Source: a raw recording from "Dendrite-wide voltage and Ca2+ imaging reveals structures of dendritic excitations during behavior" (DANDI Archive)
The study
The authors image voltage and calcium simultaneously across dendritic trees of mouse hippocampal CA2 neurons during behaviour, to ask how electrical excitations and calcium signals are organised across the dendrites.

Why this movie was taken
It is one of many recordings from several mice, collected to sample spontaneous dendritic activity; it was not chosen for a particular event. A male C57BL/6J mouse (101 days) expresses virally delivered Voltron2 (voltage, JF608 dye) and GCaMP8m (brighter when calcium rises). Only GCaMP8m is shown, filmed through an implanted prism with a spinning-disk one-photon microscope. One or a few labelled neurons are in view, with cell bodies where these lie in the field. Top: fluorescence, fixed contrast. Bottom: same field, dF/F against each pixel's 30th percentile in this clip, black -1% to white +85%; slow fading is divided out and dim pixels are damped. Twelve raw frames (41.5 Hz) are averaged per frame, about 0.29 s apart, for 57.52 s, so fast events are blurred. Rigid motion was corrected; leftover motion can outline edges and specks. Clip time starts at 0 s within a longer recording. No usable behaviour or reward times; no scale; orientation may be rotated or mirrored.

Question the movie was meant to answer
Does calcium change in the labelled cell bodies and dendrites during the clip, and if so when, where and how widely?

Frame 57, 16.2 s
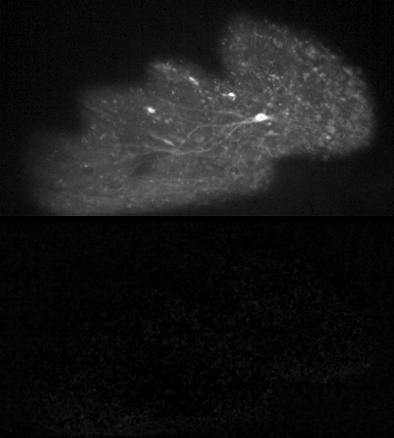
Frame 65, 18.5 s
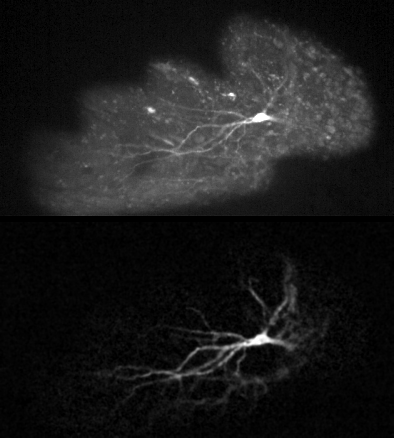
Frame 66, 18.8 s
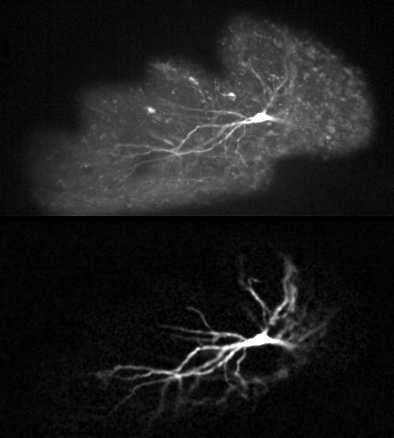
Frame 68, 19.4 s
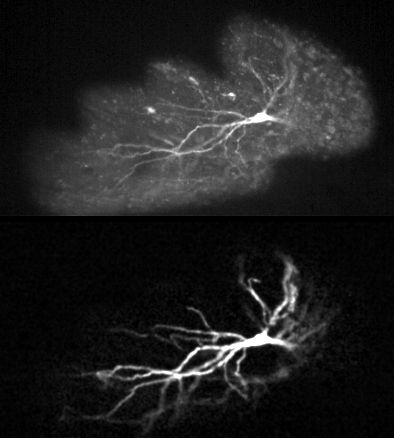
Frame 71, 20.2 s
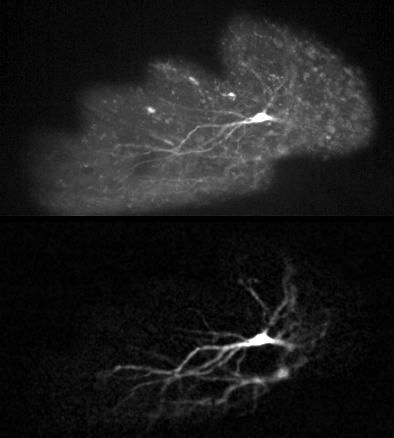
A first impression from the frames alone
The same multi-cell sequence seems to run twice, about 25 s apart, with the end of an earlier run at the clip start. Frames and noted times give one ordering twice. The marginal cell rises at 13.9 and 38.7 s, and the main cell's small tree-wide transient follows at 14.2 and 39.0 s. The main episode starts at 17.3 and 42.2 s, with clear strengthening at 18.5 and 43.9 s. The edge cell peaks at about 20.2 and 45.1 s, the main cell fires a last burst at 20.8 and 46.0-46.2 s, and the dim cell rises at about 23.1-24.0 and 48.8 s. Lags between matching events are all close to 25 s. The opening (edge and main filled, then main alone by 0.6 s, dim cell at 4.0 s) looks like the tail of a third run, about 20 s before the second. The notes treat the episodes as loosely shared drive and do not mention this order. Hippocampal cells, including CA2 cells, can have place fields, and the session name contains VR, so repeated laps with each cell firing at its own position or task phase is a tempting guess. An internally generated or arousal-linked sequence is also possible. Unmatched events (33.2, 36.1-36.4, 37.6, 39.6 and 56.4 s) and the small number of repeats limit confidence.

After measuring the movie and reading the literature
Two hippocampal neurons repeat a joint firing episode
In one mouse, two clearly recorded neurons fired together in the same order in two episodes about 25 seconds apart, with two fainter neurons firing before and after in both, which fits a repeated behaviour but cannot be proved from two runs without a behaviour record.

The claim needs two tests that cannot be run here: alignment to behaviour, and recurrence in the rest of the recording. The cause is therefore untested.

What is seen is a repeated arrangement of activity in four CA2 cells. A marginal spindle-shaped cell brightens for one frame, and in the next frame the main cell gives a small tree-wide transient. About 3 s later the main cell starts a strong episode; the edge cell joins, peaks late, the main cell fires a last burst, and a dim neuron flashes. This happens in 2 of 2 full runs, with lags of 83-89 frames, mostly 86 (24.9 s). The clip opens with a matching tail, roughly 20 s before the next edge peak, so the interval is not fixed.

How firm is it? Sliding every cell independently gives p of 0.002-0.018 over a range of thresholds. That rests largely on 2 of 4 cells, main and edge (0.005-0.032), which may simply burst together. The order added by the marginal and dim cells is significant in only 2 of 8 settings (0.017-0.146). Events at 33.2, 37.6 and 56.4 s have no partner. The lag was chosen after looking.

Residual brain position, measured away from active dendrites, shifts between two levels, and both full main episodes begin within a frame of a shift (p = 0.015, or 0.02-0.06 under looser counting). This hints that a change of posture, running or arousal accompanies the main episode. The position trace is not itself significantly periodic (p = 0.29 and 0.066), and no cell's events are significantly confined to one level.

Could processing have made it? Averaging twelve frames blurs timing to 0.29 s, so the one-frame lead of the marginal cell is only an order of bins. The 57 s excerpt allows just two runs at this lag, and its choice may favour it. The projection mixes overlapping cells; contaminated frames were excluded. Uncorrelated noise excludes reused frames.

The best inference is a repeated behavioural cycle (about 50%); shared state drive without a true order is the main rival (about 30%). Place coding is possible but unproven: VR in the session name is a hint only. None of 5 movies from other mice showed the sequence, but they could hardly test it; one has two burst groups at a similar lag, a caution about chance.

The nearest paper opened, PMC9393711, already shows rat CA2 cells keeping their firing positions over laps. What remains is one small example in mouse with whole trees visible. The preprint itself could not be read.

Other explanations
1. Shared drive by movement or arousal state, without any phase-specific order (about 30%). For: main and edge burst together, starting at the brain-position shift; significance rests on those two cells. Against: marginal and small main events lead the main episode by 11-13 frames in both runs, and dim follows the edge peak by about 10-14 frames in all three tails; but these are the weakly supported cells. State occupancy was tested and not significant.

2. Chance alignment of separate bursts (about 12%). For: two runs, post hoc lag, unmatched events at 116, 131 and 196, and a similar two-group lag in a different mouse. Against: all-cell p 0.002-0.018.

3. Internally generated sequence without a behavioural cycle (about 6%). Not testable here.

4. Artefact (about 2%). Reused frames excluded by uncorrelated noise. Brain movement of under 0.1 px cannot draw separate dendritic trees. Bleed-through does affect dim and marginal masks during large bursts, so those frames were not counted.

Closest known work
Nearest: PMC9393711 (opened). Rat CA1 and CA2 place cells keep the same firing position over blocks of 20 laps. Same: CA2 cells active in a repeatable arrangement over laps. Differs: electrodes in rats, known position, many laps. Left as new: only the view of whole dendritic trees of neighbouring mouse CA2 cells in two similar episodes; no new principle.

PMC4737730 (opened): rat CA2 neurons have place fields, larger and less informative than in CA1. Differs: open field, no sequence timing.

PMC13475495 (opened): CA3 somatic and dendritic calcium in virtual navigation, a subset tuned, with variable lap reliability. Differs: CA3, known position.

PMC10327443 (opened): CA1 voltage imaging on a 180 cm virtual track with end reward. Does not establish this session's task.

PMC13400744 (opened): CA1 place cells modulated by behavioural state in immobility; cites CA2 cells firing in immobility. Supports the state rival.

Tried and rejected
- NMF split cells and mixed edge with main; template onset regression replaced it.
- Simple masks gave false dim and marginal events in big bursts.
- First drift windows overlapped dendrites; repeated on clean tissue. The vertical axis again peaked at 88 frames; the horizontal axis showed no cycle (0.10 at 69).
- Tissue sharpness (0.72 at 86 frames) dips with calcium and was discarded as contaminated.
- Brain-position recurrence as evidence of a behavioural cycle: failed surrogate tests (p = 0.29, 0.066).
- Cell-by-state occupancy: not significant for any cell.
- Fixed 25 s clock: not supported, the previous edge-to-edge interval appears to be roughly 20 s.
- Same pattern in other movies: 0 of 5.

